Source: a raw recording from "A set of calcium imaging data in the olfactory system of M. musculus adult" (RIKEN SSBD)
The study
In vivo two-photon GCaMP imaging (Olympus FV1000) of sensory neuron cell bodies, their axon terminals in olfactory bulb glomeruli, and mitral/tufted cells, comparing activity during nasal airflow and during odors at several dilutions.

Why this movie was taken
It is one trial of many, in a collection made to compare airflow conditions and odors. It shows mitral/tufted cells, inferred to be dendrites in glomeruli; the GCaMP variant is not recorded. Odor: octylamine 1:100 (from the file label). Airflow: one artificial sniff per 0.6 s (inferred). Odor onset is inferred at about 54 s; its end is not given. Both panels show the same 509 x 24 µm strip, 0.66 µm per displayed pixel. Top, gray: fluorescence, gamma 0.8, lightly smoothed. Bottom: dF/F against the mean of 47-52 s: black no change, red +30%, yellow +80%, white +150% or more, blue -25%, cyan -50%. There are 207 frames, 0.106 s apart, each the mean of 3 scans, covering 47.0-68.8 s of a 76 s recording. The 4 µm blur limits fine detail; the detector offset was not subtracted, and motion and bleaching were not corrected.

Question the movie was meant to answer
Does fluorescence change along the strip during periodic airflow and around the inferred odor time, and if so where, when and in which direction?

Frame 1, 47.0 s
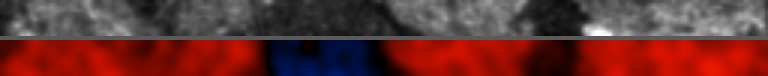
The strip most likely crosses several olfactory bulb glomeruli, where GCaMP in mitral and tufted cell dendrites reports calcium entering as these output neurons depolarize. Each glomerulus gathers axons from sensory neurons expressing one odorant receptor. Their glutamate excites the dendritic tufts, while periglomerular and short-axon cells supply inhibition within and between glomeruli. In other work many sensory neurons also respond to airflow pressure, so sniffing alone can drive the bulb. The experiment asks how such airflow-driven activity, paced here at about one sniff per 0.6 s, relates to the response to octylamine, expected near 54 s.

No odor should be present yet, but the dendrites are not uniformly at rest. The brightly labelled, mottled tufts on both sides sit roughly 20-30% above their own 47-52 s mean, whereas a dim, glomerulus-sized territory about 80 µm wide between them lies modestly below its mean. The dark gap farther along, probably sparsely labelled periglomerular tissue, hardly departs from baseline. This may be one phase of a sniff cycle, with airflow exciting most tufts while the dim territory is inhibited or out of phase. A single frame cannot establish rhythm; bleaching could raise early values, but alone would not explain the opposite sign.

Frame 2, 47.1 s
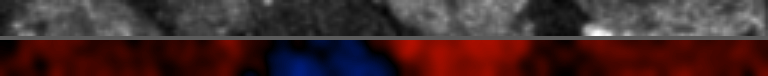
Calcium is already falling in most of the tufts, but not at the same rate everywhere. Within about 0.1 s the dendrites at both ends of the strip drop from roughly 20-30% above their mean to about 10%. The bright tuft between the dim territory and the dark gap loses much less, staying near 20%. The dim territory remains modestly below its mean.

Bleaching is too slow to explain this drop, and a simple laser fluctuation should have scaled all regions alike. Small tissue movement remains possible. More likely, excitation from the last sniff is ending and calcium is being pumped out and buffered, with GCaMP fluorescence following. The slower tuft may receive its sensory input later in the sniff or be less strongly curtailed by local inhibition. Two frames cannot distinguish these options. If sniffing drives the change, the tufts should rise again within about 0.6 s, in the same order.

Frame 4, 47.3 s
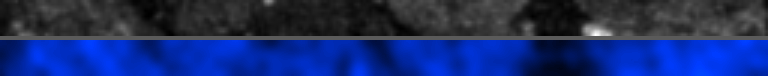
Calcium signal now drops across all the glomerular tufts, as expected if the last sniff's excitation has ended and calcium is being cleared faster than it enters. In about 0.2 s the dendrites at both ends go from just under 10% above their mean to about 20% below it. The bright tuft lags: it is still near its mean when its neighbours are already some 10% below, then it falls to nearly 20% below. This supports a later or longer drive to that glomerulus.

The dim territory also sinks further, by a smaller amount. It is therefore not simply opposite in phase, as I had suggested; it probably peaks and declines earlier, or has a weaker cycle.

The sparsely labelled gap changes by only about 10 points, which gives some evidence against a uniform loss of illumination, although an unsubtracted detector offset would also damp its change. Such a fast fall is demanding for GCaMP, so slight axial tissue motion may add to it. Recovery at the sniff interval is still untested.

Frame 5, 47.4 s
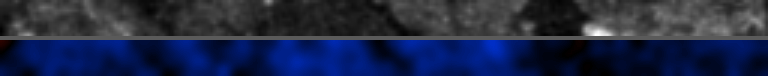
Calcium signal is already recovering in the dendrites at both ends of the strip, probably because the next sniff's sensory input has begun to depolarize them. Beyond the dark gap, the tufts climb from just over 20% below their mean to about 5% below it in 0.1 s. Those at the opposite end recover less, to about 10% below. The bright tuft before the gap rises only some 6 points and is still about 12% down. It also lagged during the fall, so this glomerulus probably receives its drive later in the sniff, or early inhibition delays it.

The dim territory also stays low, which gives no support to my suggestion that it cycles earlier than its neighbours; a later or weaker drive now fits better.

The unequal recovery argues against a global laser change, though this speed leaves room for tissue motion. A sniff rhythm predicts a peak in the end tufts near 47.6 s.

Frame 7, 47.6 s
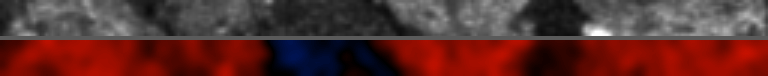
The next sniff has probably re-excited the mitral and tufted cell dendrites: about 0.6 s after the movie's first high, most tufts are back to roughly 15-20% above their mean, as a sniff rhythm predicted. The dendrites at both ends make most of this climb within the first 0.1 s, then gain little. The bright tuft before the gap is only slightly above its mean at that point and catches up over the next 0.1 s. Having lagged in the fall and again in the rise, this glomerulus most likely has a later drive, whether from its sensory neurons or from early inhibition.

The dim territory also recovers, but more slowly, from about 17% below its mean to nearly baseline, with its border toward the first tufts still sharp. Its upward drift while its neighbours level off could be a delayed, weak sniff response, or a slow fluctuation of its own that has nothing to do with the sniff; one cycle cannot tell. GCaMP's fast, steep swings still leave room for sniff-locked tissue motion, and one cycle does not prove periodicity.

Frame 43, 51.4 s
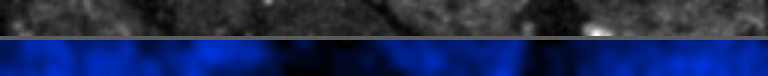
Sniffing still drives these dendrites in much the same way before the expected odor. Most tufts swing from about 20% below their mean to about 20% above it every 0.60 s, and the 51.2 s peak falls six such intervals after that at 47.6 s. In trials of this odor with steady airflow the same tufts show no such rhythm before odor, so the air pulses are needed for it. Receptor mechanosensitivity is the usual explanation (PMC8007577); the tufts' fine texture stays the same at peak and trough, so tissue motion is an unlikely main cause.

The bright tuft still trails, but averaged over the sniffs only by 0.03-0.04 s, and it did not trail clearly in the repeat trial. The delay is therefore slight and not a dependable property of that glomerulus.

The dim territory has no clear sniff rhythm. It wanders over seconds instead, up to about 14% above its mean near 48.8 s, below it by 49.1 s, up about 10% at 51.0 s and down again now. These may be slow spontaneous fluctuations in its input or inhibition. Its neglect of the air pulses beside strongly cycling neighbours also argues against shared motion.

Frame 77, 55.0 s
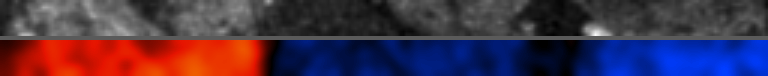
The odor response has probably begun, and it is confined to particular glomeruli. The mitral and tufted cell dendrites between the dim territory and the strip's near end jump from about baseline to roughly 25-40% above their mean within 0.1 s, most strongly beside the dim territory, when the sniff rhythm should take them toward a trough. All tufts completed a normal sniff cycle just before, so octylamine probably recruits sensory input here slightly earlier in the sniff than air alone does. The response stops sharply at the dim territory's border, as expected if receptor-specific axons drive separate glomeruli; tissue motion is unlikely to produce that.

The far-end tufts fall to about 20% below their mean, no deeper than their last trough, so lateral inhibition is not evident. The dim territory dips by only about 7% and, as throughout the baseline, shows no consistent sniff rhythm.

The same dendrites begin to respond within about 0.2 s of this moment in the repeat trial and in two steady-airflow trials of this odor, so odor probably reaches the receptors at about 55 s, rather than at the 54 s first estimated. A response on later sniffs would confirm it.

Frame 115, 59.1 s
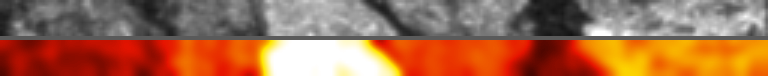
Octylamine has now recruited every tuft, one after another, and drives the dim territory most strongly. On the first odor sniff the near-end dendrites peaked at 55.3 s, 60-80% above their mean; the far end followed within 0.1 s at about 75%, and the dim territory leapt from baseline to nearly 120% by 55.5 s. Its glomerulus probably receives axons from octylamine-sensitive sensory neurons. It peaked near 120% for four sniffs, then grew, and now reaches at least 150%, dropping only to about 100% between sniffs. Odor input probably outlasts each sniff, or calcium and slow GCaMP unbinding carry over.

Both ends have weakened since: the far end now swings between about 10 and 65%, the near end between about 0 and 35-60%. Receptor adaptation or growing inhibition would fit.

The bright tuft responds too. It stayed about 20% below its mean while the others lit up, then shot to about 50% at 55.5 s, fell back to 20-25%, and has regrown to about 40%. In steady-airflow trials it dips before rising, so early inhibition or a loss of input may delay it.

Sniff timing has spread: the far end trails the near end by about 0.06 s, the dim territory by 0.1 s and the bright tuft by 0.15 s.

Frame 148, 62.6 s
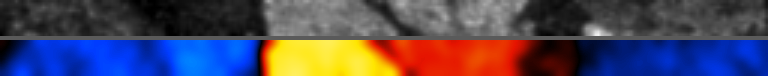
The odor drive has probably ended. Until 60.9 s each sniff still excited every tuft, the bright one increasingly. At about 61.0 s the pattern breaks within one sniff: the near-end dendrites fall through baseline and miss the next peak, the far end drops, and the bright tuft reaches its highest peak, about 65%. The repeat trial switches at the same time, and in two steady-airflow trials the odor-period rhythm stops within about 0.2 s of it, so this is most likely the offset of a roughly 6 s odor pulse train.

What follows is an after-state. The near-end tufts sank to 35-40% below their mean with almost no sniff rhythm, and only now show small rises. The far end cycles between about -20% and baseline. The dim territory stays excited, swinging between about 65 and 115%, and the bright tuft between baseline and 50%. Odor-excited glomeruli in mouse bulb often invert after odor ends (PMC13066794). Lingering local inhibition could cause it; so could reduced sensory release, since suppression elsewhere tracks falling glutamate input (PMC8059884).

The bright tuft now peaks about 0.1 s before the far end because the far end has become later in the sniff; the tuft's own timing has hardly moved.

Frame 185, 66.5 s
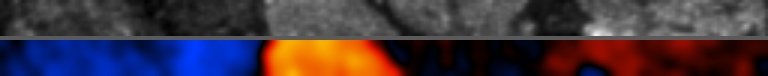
Sniff-driven activity has returned to the suppressed glomeruli, while the odor-responsive one remains excited. The near-end dendrites have regained their rhythm over about six sniffs, the outer part first: it passed baseline at its peaks by 63.8 s and now swings from about 15% below its mean to 27% above, close to its pre-odor range. The part beside the dim territory trailed by about 1 s and peaks only near 12%, so two glomeruli probably recover at their own pace. Far-end peaks climbed from about 10% to 25%. This reversal makes bleaching an unlikely cause of the earlier suppression and fits fading inhibition or returning sensory input.

The dim territory now cycles between about 40 and 90%, down from 65-115%. Before odor it ignored the air pulses; now each one moves it strongly. In steady-airflow trials its excitation decays after odor without a rhythm, so the pulses are what shape it: sniffs may carry residual octylamine to its receptors, or its dendrites may be more excitable. The bright tuft has lost its raised trough, falling 10-15% below its mean.

Timing has not reset: the near end peaks first, the bright tuft about 0.1 s later and the far end about 0.15 s later, whereas both ends moved together before odor.

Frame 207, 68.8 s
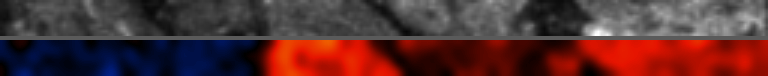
The odor-responsive glomerulus is losing its sustained excitation but keeps its sniff rhythm. Calcium signal in the dim territory's dendrites now swings between about 15 and 46% above its mean, against about 36 to 80% two seconds earlier. The cycle has shifted down with its size shrinking less, from about 45 points to 30, so each sniff probably still delivers effective input while tonic drive fades. With odor delivery probably over since about 61 s, clearance of residual octylamine is the simplest reason, though receptor adaptation could add. The signal drops some 45 points within about 0.3 s, which makes slow GCaMP unbinding, one of my options at 59.1 s, an unlikely main cause of the earlier raised troughs; continuing input between sniffs fits better.

The outer near-end dendrites peak near 30%, and the part beside the dim territory now reaches about 25%, so its recovery is nearly complete. The bright tuft cycles from about -17% to +27%. The far-end tufts peak at about 35%, still about 0.15 s after the near end, so the pre-odor timing has not returned. Neighbours holding or gaining signal argues against bleaching.

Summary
In olfactory bulb glomeruli, sensory axons excite mitral and tufted cell dendrites, while local interneurons can inhibit them (PMC6565375); GCaMP reports the resulting calcium. Before odor, most tufts cycled every 0.60 s between about 20% below and 20% above their mean, following the air pulses. The dim territory showed only slow fluctuations.

Odor input arrived at about 55.0 s. The near-end dendrites responded first, peaking at 55.3 s, followed within 0.1-0.2 s by the far end, the dim territory (nearly 120%) and the bright tuft (about 50%). The dim territory then grew to at least 150% by 59-61 s, while both ends weakened.

At about 61.0 s the pattern broke, probably because odor delivery ended. The near end sank to 35-40% below its mean and almost lost its rhythm for about 1.5 s; the far end cycled at or below baseline; the bright tuft peaked at 65%. Both ends regained sniff-driven activity by 66.5 s. The dim territory declined slowly with a strong sniff rhythm, still peaking near 46% at 68.7 s.

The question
Yes, fluorescence changes along the whole labelled strip. Before odor, every tuft except the dim territory rises and falls at the sniff interval. From about 55 s all rise: the dim territory most and longest, both ends strongly, the bright tuft briefly at first and then increasingly. From about 61 s both ends fall below their mean, the near end most deeply, then recover.

The movie answers where, when and in which direction clearly for this trial, and a repeat trial gives the same sequence. Two steady-airflow trials of this odor lack the pre-odor rhythm, so the air pulses are needed for it, and they place odor at about the same 55-61 s. The cause is answered only partly: odor times are still inferred, there is no blank trial, and the uncorrected detector offset makes percentages hard to compare between glomeruli.

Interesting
1. The earliest responders, the near-end dendrites, became the most suppressed once odor ended and nearly lost their sniff rhythm. Post-odor inversion is known in mouse bulb glomeruli (PMC13066794). Lingering inhibition could cause it, but suppression elsewhere mostly followed reduced glutamate input (PMC8059884). The reversal is clear, the mechanism a guess. Imaging sensory terminals in the same glomeruli, or blocking GABA receptors locally, would separate these.

2. Odor spread the sniff timing. Both ends peaked together before; during odor the far end trailed by about 0.06 s and the bright tuft by 0.15 s, and after odor the far end trailed by about 0.15 s. The repeat trial agrees. Timing could carry odor information beyond amplitude, and the trace outlasts the odor. Faster line scans with recorded sniff pressure would test it.

3. The glomerulus that ignored air pulses before odor gave the largest odor response and then followed sniffs strongly, even after odor. In steady airflow it instead rose slowly over several seconds with little rhythm. Its sensory neurons may be barely pressure-sensitive, while pulsed flow shapes how octylamine reaches them; persistent excitability is an alternative. Offset alone cannot explain the contrast, because its absolute pre-odor swing was also far smaller than its neighbours'. Varying airflow and odor dilution would test it.

